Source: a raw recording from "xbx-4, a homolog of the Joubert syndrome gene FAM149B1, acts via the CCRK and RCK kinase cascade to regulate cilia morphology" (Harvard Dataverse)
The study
The authors study XBX-4, the worm homolog of the Joubert syndrome protein FAM149B1, in sensory cilia of live C. elegans, comparing wild type with mutants of dyf-18, which encodes the worm CCRK kinase. The collection was made to produce kymographs and measure particle velocities in amphid, phasmid and AWA cilia. It includes recordings used for kymographs and others filed as not moving or discarded, so movement cannot be assumed.

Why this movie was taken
It is one wild-type recording of the tail, at the cilia of the phasmid sensory neurons. Grey is XBX-4::GFP, expressed from the xbx-4 promoter (promoter and tag order inferred from the file name). Dendrites and tissue autofluorescence may also appear. Single plane, one channel (488 nm), 512 x 512 px, 0.133 µm per pixel; 397 frames, 0.301 s apart, 0 to 119.1 s. No stimulus is recorded; age, immobilisation and body orientation are unknown. Lightly smoothed, fixed contrast with gamma 0.5 (brightest spots may clip), no bleach correction. Probably motion-aligned before deposit: shifting black edges and whole-image jumps or rotations can be artefacts.

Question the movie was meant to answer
Where is XBX-4::GFP in wild-type phasmid cilia, and do any labelled particles move along them, in which direction and how fast?

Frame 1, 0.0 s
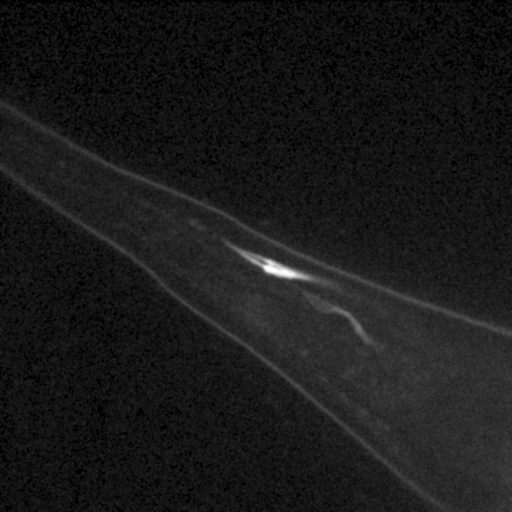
The phasmids are paired sensory organs in the worm's tail. On each side, the PHA and PHB neurons send dendrites backward, each ending in a cilium that reaches the outside through a channel formed by glia. In other work, kinesin-2 motors carry intraflagellar transport trains tipward at about 0.75 µm/s in the middle segment and 1.2 µm/s in the distal segment, and dynein-2 brings them back at about 1.1 to 1.35 µm/s [PMC3112216]. The DYF-18 kinase helps regulate cilium structure. XBX-4 is the worm homolog of a Joubert syndrome protein, and the recording asks where it sits in normal cilia and whether it travels with such trains.

XBX-4::GFP is already strongly concentrated in one phasmid ending. The body narrows toward the tail tip, so the ending's two slender posterior strands, which join into one tapering line, are probably the PHA and PHB cilia lying side by side. They run about 7.5 µm, close to the roughly 8 µm of a whole phasmid cilium [PMC11043347]. The abrupt rise in signal at their front therefore probably marks the ciliary bases, and the very bright, partly clipped stretch ahead of it is probably mostly dendrite ending, where transport proteins pool before entry; it could still include proximal cilium. Signal then fades anteriorly, because the dendrites hold less protein or leave the focal plane. A fainter, wavy process farther forward could be a dendrite or autofluorescent rectal cuticle. One frame cannot reveal transport.

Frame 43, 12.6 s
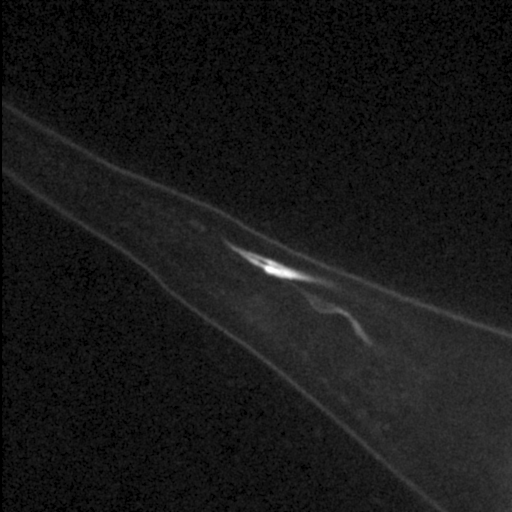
The phasmid neurons send XBX-4::GFP tipward along their cilia while its overall distribution stays put. From about 3.5 to 8 s a faint brightening runs from 1.6 to 6.2 µm past the presumed bases, at about 1.0 µm/s. It rises only some 5 to 10% above the protein already there. Such streaks recur, and across this interval tipward motion clearly exceeds motion toward the base. The speed is typical of kinesin-2-driven intraflagellar transport, so XBX-4 probably rides these trains, though no motor is labelled. Movement back toward the base does not stand out.

The large pool keeps its place at the presumed bases and dendrite endings, and the strands keep their length and brightness. Steady arrivals and departures could maintain this pattern, and a partly anchored pool could do so as well. Signal nearer the dendrites has already fallen by about a tenth, and the wavy process by slightly more, which fits bleaching or a small focus change.

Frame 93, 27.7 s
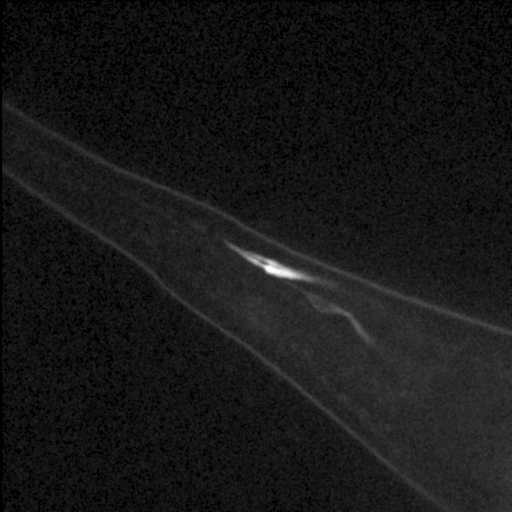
The phasmid cilia keep carrying XBX-4::GFP tipward through these 15 s. Faint brightenings travel outward at about 0.9 to 1.0 µm/s, for example around 13 to 16 s and 16 to 19 s, each about 5 to 10% brighter than the resident protein. Motion toward the base is weaker and cannot be told from slow fluctuations, so return traffic may exist without being resolved. No lasting build-up appears at the tips, which suggests that delivered protein leaves again or amounts to little.

The protein remains most concentrated at the presumed bases and dendrite endings, and the two strands hold their brightness. Signal where the dendrites begin falls by roughly 15%, the brightest pool by about 6% despite clipping, and the wavy process by about 20%. Because the wavy process fades too while the strands do not, bleaching plus a slow tilt of the focal plane explains this better than protein moving out of the base.

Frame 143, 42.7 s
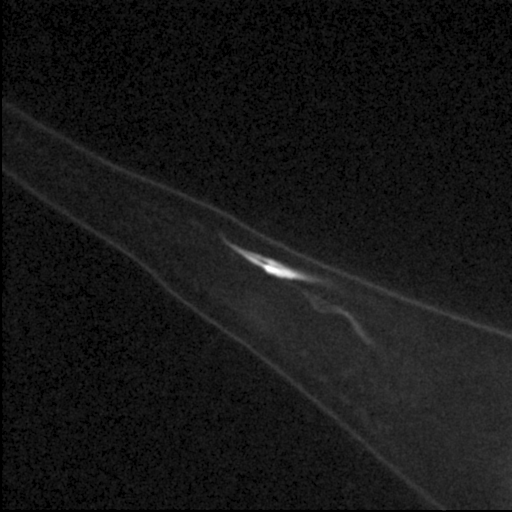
The phasmid neurons still send XBX-4::GFP tipward, but the streaks are fainter here than before; the clearest runs from about 34 to 36.5 s along the middle of the cilia at 1.2 µm/s. At the same time the posterior end changes. From about 33 to 42 s its thin, curved tip nearly doubles in brightness and can be traced slightly farther, by less than 1 µm, bending toward the nearby body wall. If it is ciliary, XBX-4 reaches the distal end at low levels.

The dendrite starts and the wavy process dim by 15 to 25% over the same seconds, while the strands hold steady. Opposite changes at the two ends point to a slow tilt or focus change that brings the distal segment into the plane and takes anterior structures out of it. Axonemes are not expected to lengthen this fast. Delivery by trains could add to the brighter tip, but it would not dim the wavy process. The brightest pool falls by about 5%, probably through bleaching or focus.

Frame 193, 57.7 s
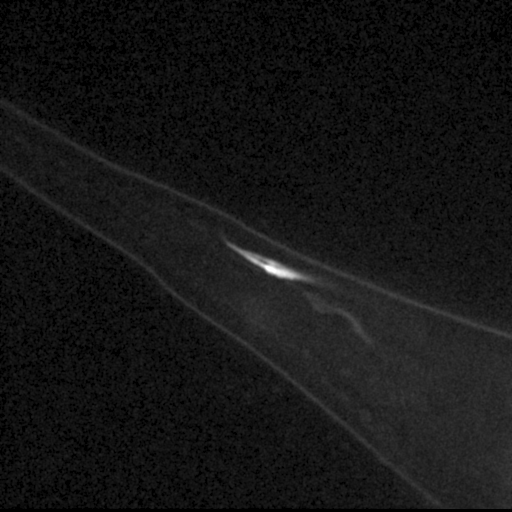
The phasmid neurons continue tipward transport of XBX-4::GFP, and both strands appear to carry it. Along the strand nearer the body wall, a faint brightening travels from close to the base to about 3.4 µm between 51 and 57 s, at roughly 0.5 µm/s. Farther along the merged strands, another moves at about 1.2 µm/s around 52 to 54 s. A slower start and faster distal run is what other worm cilia show as kinesin-II hands trains to the faster OSM-3 [PMC11043347], so a similar handover is a reasonable guess here.

The pool at the presumed bases and dendrite endings remains the brightest region, with less protein along the strands. The thin posterior tip stays traceable and flickers in brightness. Signal entering the dendrites falls by about 40% during these 15 s, and the wavy process by about 25%, while the strands lose little. Continued focus tilt with bleaching explains that pattern better than export, which should not affect the wavy process.

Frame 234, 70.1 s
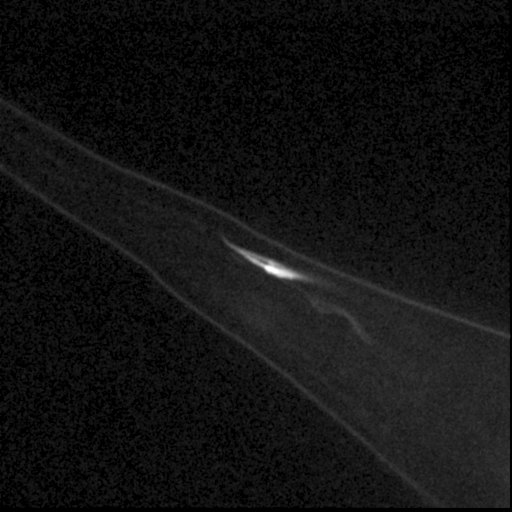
The phasmid cilia keep moving XBX-4::GFP tipward over these 12 s, with several faint streaks sloping outward and a clear excess over motion toward the base. One, at about 67 to 70 s, covers the middle of the cilia at roughly 1.4 µm/s. The thin distal tip brightens for a few seconds around 62 s and dims again, as trains arriving and turning around might cause, but focus flicker in so faint a structure could do the same. A faint inward streak at about 61 to 64 s is a candidate return trip; single streaks this weak are not secure.

The pool stays at the presumed bases and dendrite endings, dimming slowly. A spot at 62.0 s lies far from the cilia and appears only once, so it is probably a detector event. Anteriorly, the faint presumed dendrites leave the bright ending along the nearby body wall, while the wavy process turns deeper into the body. That separation makes it less likely to be these neurons' dendrite and favours rectal cuticle, though another process remains possible.

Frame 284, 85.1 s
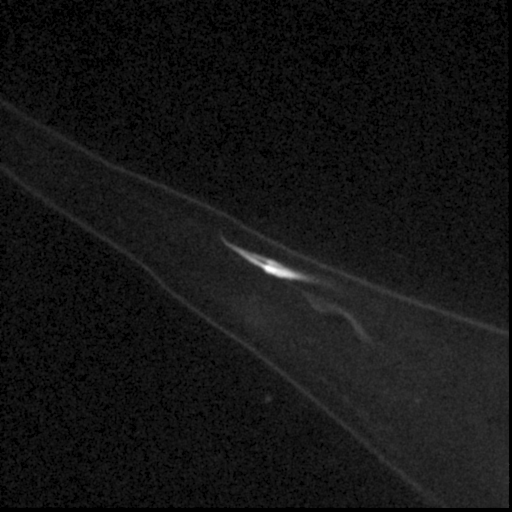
The phasmid cilia deliver XBX-4::GFP all the way into their distal ends in this interval. One streak crosses from about 3.5 to 6.5 µm past the presumed bases at 70 to 73 s, and a brighter one runs from 4.5 to 7.5 µm between 76 and 79.5 s, into the thin tip. They travel at about 1.1 and 0.9 µm/s and stand roughly 10 to 16% above the resident protein. The tip brightens in the seconds after the second arrives, as delivery would predict, although focus may contribute.

At about 84 s the dendrite starts, the front of the bright pool and the wavy process all brighten by roughly 30 to 45% within about a second. The brightest part of the pool gains only a few percent and surrounding tissue does not change. Bleaching cannot reverse, and no transport could refill separate structures together so quickly, so the worm or focal plane must have shifted. Much of the earlier anterior dimming was therefore focus. The pool still lies at the presumed bases and dendrite endings.

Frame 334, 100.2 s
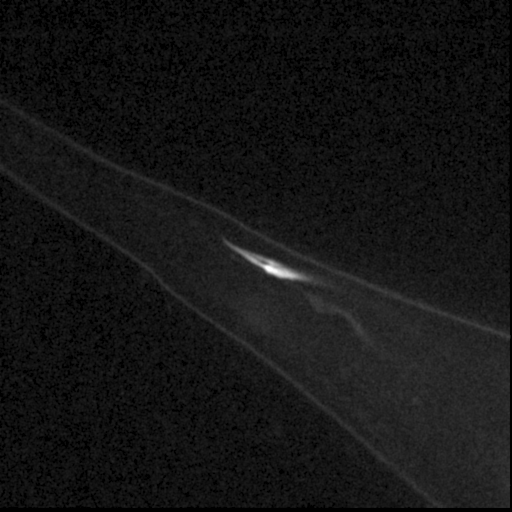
The phasmid neurons keep sending XBX-4::GFP tipward, and tipward motion is about twice as strong as motion toward the base. One faint streak can be traced from near the presumed bases at about 88 s to 5 µm along the cilia by 92 s, about 1.1 µm/s, only some 3 to 5% above the resident protein. The first 2 µm generally carry slower motion than the middle of the cilia, as expected if trains cross a crowded transition zone before speeding up.

The pool at the presumed bases and dendrite endings dims by only about 3% after the focus shift, and the two strands and the gap between them persist. The thin distal tip stays traceable through 100.2 s, with brief flicker but no loss of length. Persistent delivery without lasting tip build-up implies that protein also leaves, although return trains are not resolved. A faint spot that changes position between 85 and 90 s lies outside the worm, so it is not intraflagellar transport.

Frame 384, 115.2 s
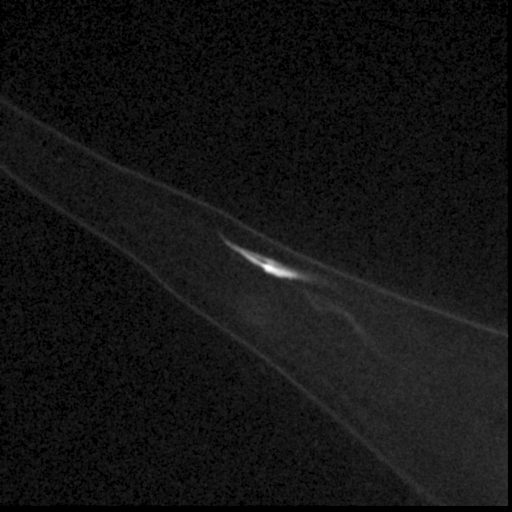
The phasmid neurons end this interval with XBX-4::GFP distributed much as before: most at the presumed bases and dendrite endings, less along the two strands, and little in the dendrites. Tipward transport is harder to see here. Streaks at about 109 to 112 s and 111 to 113 s move outward at 0.9 and 1.4 µm/s along one strand and the shared distal part, but the excess over inward motion is small and absent along the other path. Fewer or dimmer trains, or a fading signal, could explain this; the movie cannot separate them.

The thin, curved distal end stays traceable throughout, brightening for a few seconds around 105 to 108 s and then falling back, so cilium length shows no real change. The basal pool dims by about 10%, and signal entering the dendrites and the wavy process falls as well. Bleaching or focus explains this shared loss better than export from the base.

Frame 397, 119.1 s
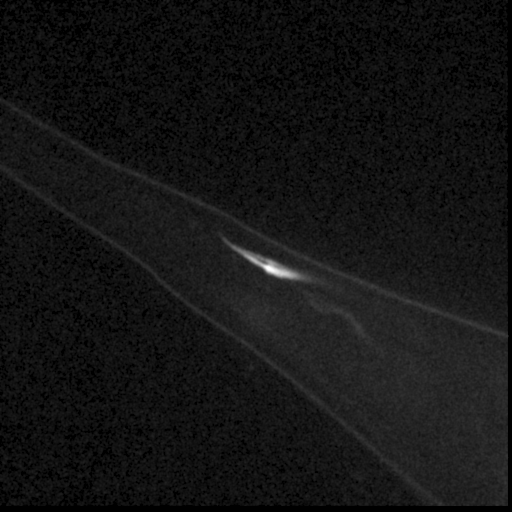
The phasmid neurons finish the recording with XBX-4::GFP still concentrated at the presumed bases and dendrite endings, weaker along the strands and traceable into the thin distal tip. Nothing beyond flicker changes over these last 4 s, a span too short to judge transport by itself: a train at 1 µm/s would cover only about half of a cilium.

Across the two minutes, the wild-type cilia combine a stable base-enriched pool with faint tipward traffic. The streaks move at about 0.5 to 0.6 µm/s in the first 2 µm and near 1 µm/s beyond, and stand only about 3 to 16% above the protein already present, which is why no train is obvious in single views. This speed pattern resembles kinesin-2-driven intraflagellar transport in other work, so XBX-4 probably travels with trains. Movement back to the base is not resolved, and photobleaching recovery could show how much of the pool exchanges.

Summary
PHA and PHB phasmid neurons sense chemicals through cilia at their dendrite ends. In other work, kinesin-2 carries trains tipward, dynein-2 returns them, and kinases including DYF-18 help regulate cilium structure. Here, one phasmid ending keeps XBX-4::GFP in a stable gradient for 119 s: highest at the presumed ciliary bases and dendrite endings, lower along two strands about 7.5 µm long, and low in the dendrites. Against this background, faint brightenings repeatedly travel tipward at about 0.5 to 0.6 µm/s near the base and about 1 µm/s farther out, only about 3 to 16% above the resident protein. Motion toward the base is not resolved.

Cilium length does not change. The thin distal tip brightens between 33 and 42 s while dendrite and wavy process dim, and at about 84 s the front of the pool, dendrites and wavy process brighten within a second. Both fit tilt or focus shifts. Over the movie the brightest pool loses about 30% and the dendrite start and wavy process about two thirds, through bleaching and focus. No physiological response is seen.

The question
The movie answers most of it. Localisation: XBX-4::GFP is concentrated at the presumed bases and dendrite endings, weaker along the cilia and weakest at the distal tip. No base or transition-zone marker confirms the exact compartment.

Movement: labelled material moves tipward along the cilia. Kymographs of all frames show tipward motion well above chance and above motion toward the base on both strands; control lines along the wavy process and tissue show no preference. Clear examples run at about 1.0 µm/s from 3.5 to 8 s, 1.1 µm/s at 70 to 73 s and 0.9 µm/s at 76 to 79.5 s, the last into the tip. The signal is weaker after 100 s. These speeds match tipward intraflagellar transport in worms (about 0.75 then 1.2 µm/s, PMC3112216), but no train protein is labelled. Return movement may occur below detection, and individual faint streaks are less secure than the overall preference.

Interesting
1. Tipward motion is slower in the first 2 µm (about 0.55 to 0.6 µm/s) than beyond (about 0.85 to 1.1 µm/s). This resembles trains crossing the transition zone on kinesin-II and being handed to faster OSM-3 [PMC11043347]. Confidence is moderate, from one worm. Measuring XBX-4 speed in kinesin-II and OSM-3 mutants would test it.

2. The strands are nearly as long as a whole phasmid cilium (about 8 µm, PMC11043347), so the bright stretch, about 4 to 5 µm long, may lie mainly on the dendritic side of the base, as a reservoir for trains. That is longer than the roughly 1 µm periciliary compartment; clipping, two staggered endings or some proximal cilium could lengthen it. Confidence is moderate. Co-imaging a basal-body marker and a transition-zone marker such as MKS-5 would test it.

3. Tipward trains are seen but returning ones are not. XBX-4 might return in smaller, dimmer groups, or leave by diffusion. Confidence is low: in simulated tests with about 30 trains in the two minutes, inward trains at 10% above the resident protein would have stood out clearly, but fewer or dimmer ones could be missed. Bleaching the cilium to remove resident signal before imaging would test this.

